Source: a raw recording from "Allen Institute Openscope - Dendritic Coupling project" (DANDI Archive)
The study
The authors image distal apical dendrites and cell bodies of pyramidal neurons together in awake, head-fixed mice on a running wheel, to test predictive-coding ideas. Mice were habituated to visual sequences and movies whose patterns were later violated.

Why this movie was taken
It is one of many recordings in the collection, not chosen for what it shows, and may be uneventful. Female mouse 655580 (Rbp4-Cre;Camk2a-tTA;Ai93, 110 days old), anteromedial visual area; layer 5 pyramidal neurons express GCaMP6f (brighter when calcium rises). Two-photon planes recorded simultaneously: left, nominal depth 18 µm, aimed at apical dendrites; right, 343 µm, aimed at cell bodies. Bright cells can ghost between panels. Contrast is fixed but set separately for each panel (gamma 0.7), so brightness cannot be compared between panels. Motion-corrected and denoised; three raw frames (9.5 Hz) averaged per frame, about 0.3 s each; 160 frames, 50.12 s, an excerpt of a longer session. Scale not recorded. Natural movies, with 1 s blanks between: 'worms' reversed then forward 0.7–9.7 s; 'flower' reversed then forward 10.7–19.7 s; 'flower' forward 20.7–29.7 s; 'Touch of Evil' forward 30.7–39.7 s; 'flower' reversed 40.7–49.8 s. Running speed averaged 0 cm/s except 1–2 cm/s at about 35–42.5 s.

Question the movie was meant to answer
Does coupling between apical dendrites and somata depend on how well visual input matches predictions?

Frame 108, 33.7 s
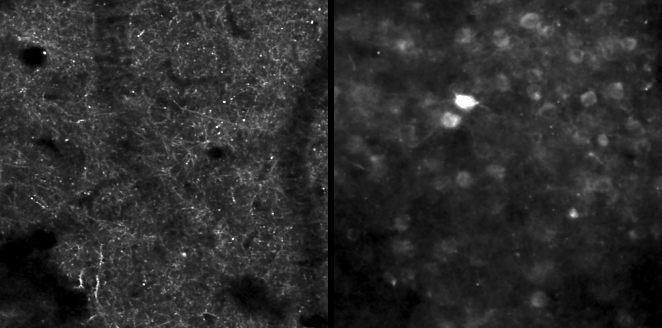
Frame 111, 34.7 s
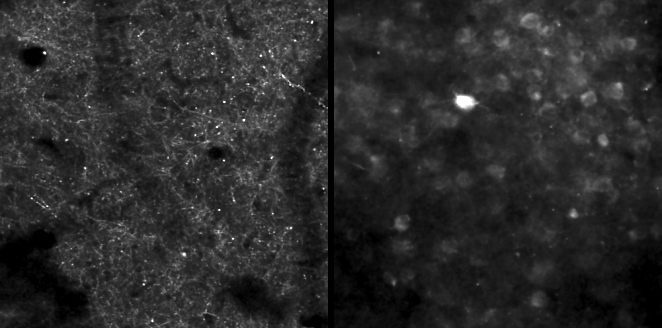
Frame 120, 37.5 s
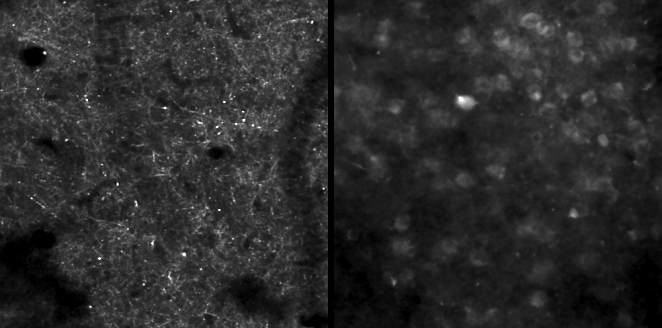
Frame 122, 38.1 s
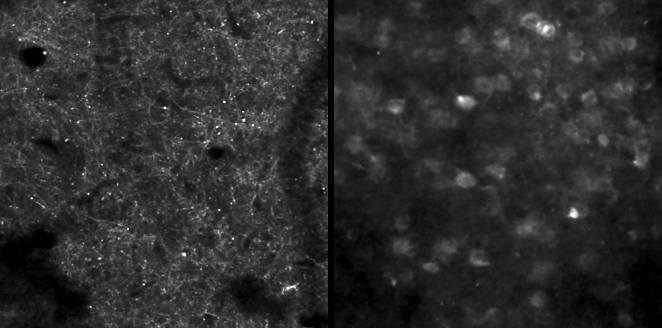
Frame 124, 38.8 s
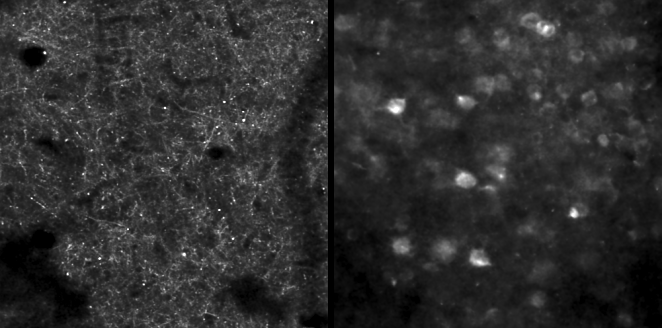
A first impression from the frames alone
Cell outlines change shape together around the running bout, so the sampled depth may have shifted and contributed to the 38-41 s 'recruitment'. Seen: until about 32.8 s the mid-field soma is a faint blur, its neighbour is a smooth oval, and a small structure above them is an open curl. From 33.7-37.5 s the soma gains a firm outline, the neighbour becomes triangular with a bright spot, and the curl becomes a small closed ring. The angular and round somata lose outline in the same period and partly regain it by 42.9-44.1 s. Inference: calcium changes brightness but should not redraw several outlines together, so a small axial shift of the tissue is likely. It begins slightly before the reported run, so posture may be involved. The late group, the diffuse rise in both planes and the many-site tuft flash at 39.1 s could be partly focus changes. Real firing is still likely, because some cells rise strongly and at different times.

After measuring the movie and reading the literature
Deep tissue briefly left focus during a run
Around one short, slow run, 16 of 135 small stable landmarks in the deep image plane faded and came back, as expected if the tissue moved slightly in depth, but the eight cells that lit up during or just after it brightened far more than that shift can explain.

Two tests this claim needs could not be run: matching to a z-stack, and repeating the event in another running bout. Depth was therefore not measured, and a cause by running rests on one bout in one mouse.

What is seen is this. In the deep plane, 16 of 135 small stable landmarks faded at 38 s and came back; the same rule gave at most 3.9% elsewhere in the clip. The clearest were almost gone at 36-38 s and sharp again by 42-43 s. Sideways movement stayed below 0.6 pixel even locally. A brief depth shift of the tissue is the likeliest reading, about 85%. Against it: most landmarks did not meet the rule, the median steady landmark dimmed by only 13%, comparison with the previous day's images was inconclusive, and a control movie without running reached 5 of 49.

The first reader's outline changes hold for two of five named structures. The mid-field soma and its neighbour changed modestly before firing. The curl varies throughout, and the angular and round somata kept their shape at 35-37.5 s.

The shift does not explain the 38-41 s recruitment. All eight later-bright cells were still at 0.99-1.29 times baseline when example landmark contrast was 0.37. At similar contrast during recovery, seven were at 2.0-6.8 times and the eighth rose later, to 5.9 times. All eight showed peaks again at 43-48 s. Their firing is real, with at most a modest focus contribution.

Processing matters for timing. Background noise stays correlated for about 6.3 s, which implies that denoising mixes roughly 3 s either side of each frame. A true step at 36.0-40.5 s, inside the run, fits as well as an earlier start, so no pre-run posture change is required. A larger denoising artefact cannot be fully excluded without raw frames.

The superficial plane showed no landmark loss at the bout; some structures brightened, probably with activity. Its diffuse rise and tuft flash are therefore not shown to be focus changes, nor are they excluded as such.

Run-linked depth shifts are known: Ryan and colleagues measured shifts commonly up to 5 um in mouse visual cortex, with small structures dimming or brightening (PMC7318612). The only new hint is an unequal effect on two planes, and that is untested beyond this bout. The practical result is a caution about small structures at about 34-42 s in this recording, while its large somatic responses stand.

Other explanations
1. Calcium changes only (about 8%). For: cells and some puncta change with their own activity; surround ring up 4%; the recruited cells are active then. Against: steady puncta lose contrast after linearising and local subtraction, and recover together.
2. Depth shift created the recruitment (about 3%). Against: matched-contrast comparison in 8 of 8 cells and later transients.
3. Local xy warping (about 5%). For: tile shifts slightly above control. Against: maximum 0.57 px, well inside the search radius.
4. Processing: denoising, three-frame averaging, 8-bit gamma display or excerpting. Blur of about +-3.1 s certainly shapes the timing and could alter faint puncta; raw frames are unavailable, so production of the whole effect by denoising is not excluded (about 5%). Fixed contrast and linearising argue against display scaling; averaging or excerpting would not remove selected puncta.
5. Equal rigid shift of both planes: not shown. The superficial plane lost no landmarks, against a rigid shift unless its puncta are less depth-sensitive or masked by activity.
6. Shift unrelated to running (about 15%): other no-run movies show smaller losses, one of 5/49.

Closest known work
PMC7318612 (opened at passages): head-fixed mouse V1 at 180-300 um; running commonly shifts the imaging plane by up to 5 um, never above 8 um. Its text for Fig. 2E describes one ROI dimming and another brightening in two running bouts, and for Fig. 7C depth shifts with locomotion. Same: locomotion-linked, reversible changes of small structures, somata less affected. Differs: VIP boutons in V1 and measured depth; here L5 neurons in AM, two planes, no z-stack, 1-2 cm/s. Left as new: only the hint, from one bout, that the deep plane was affected and the superficial plane was not.
PMC10192216 and PMC10860604 (opened at passages): same programme, Z-drift anticipated.
PMC6974354 (search listing only, not opened): soma-tuft coupling and locomotion.

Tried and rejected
Depth template from the same field a day earlier: small fine-scale rise in the deep plane (0.013 against about 0.002, SD about 0.005), no response in the superficial plane; did not give direction and does not independently confirm the shift. First puncta count selected on the change itself and had a large null (39 up, 52 down against 53 up, 85 down of 316), so it was replaced. PCA and frame similarity mark 39 s in both planes but mix depth with activity. A check failed on a library argument; a check returned nothing and was rerun as 36 and 37. Some searches gave nothing useful.

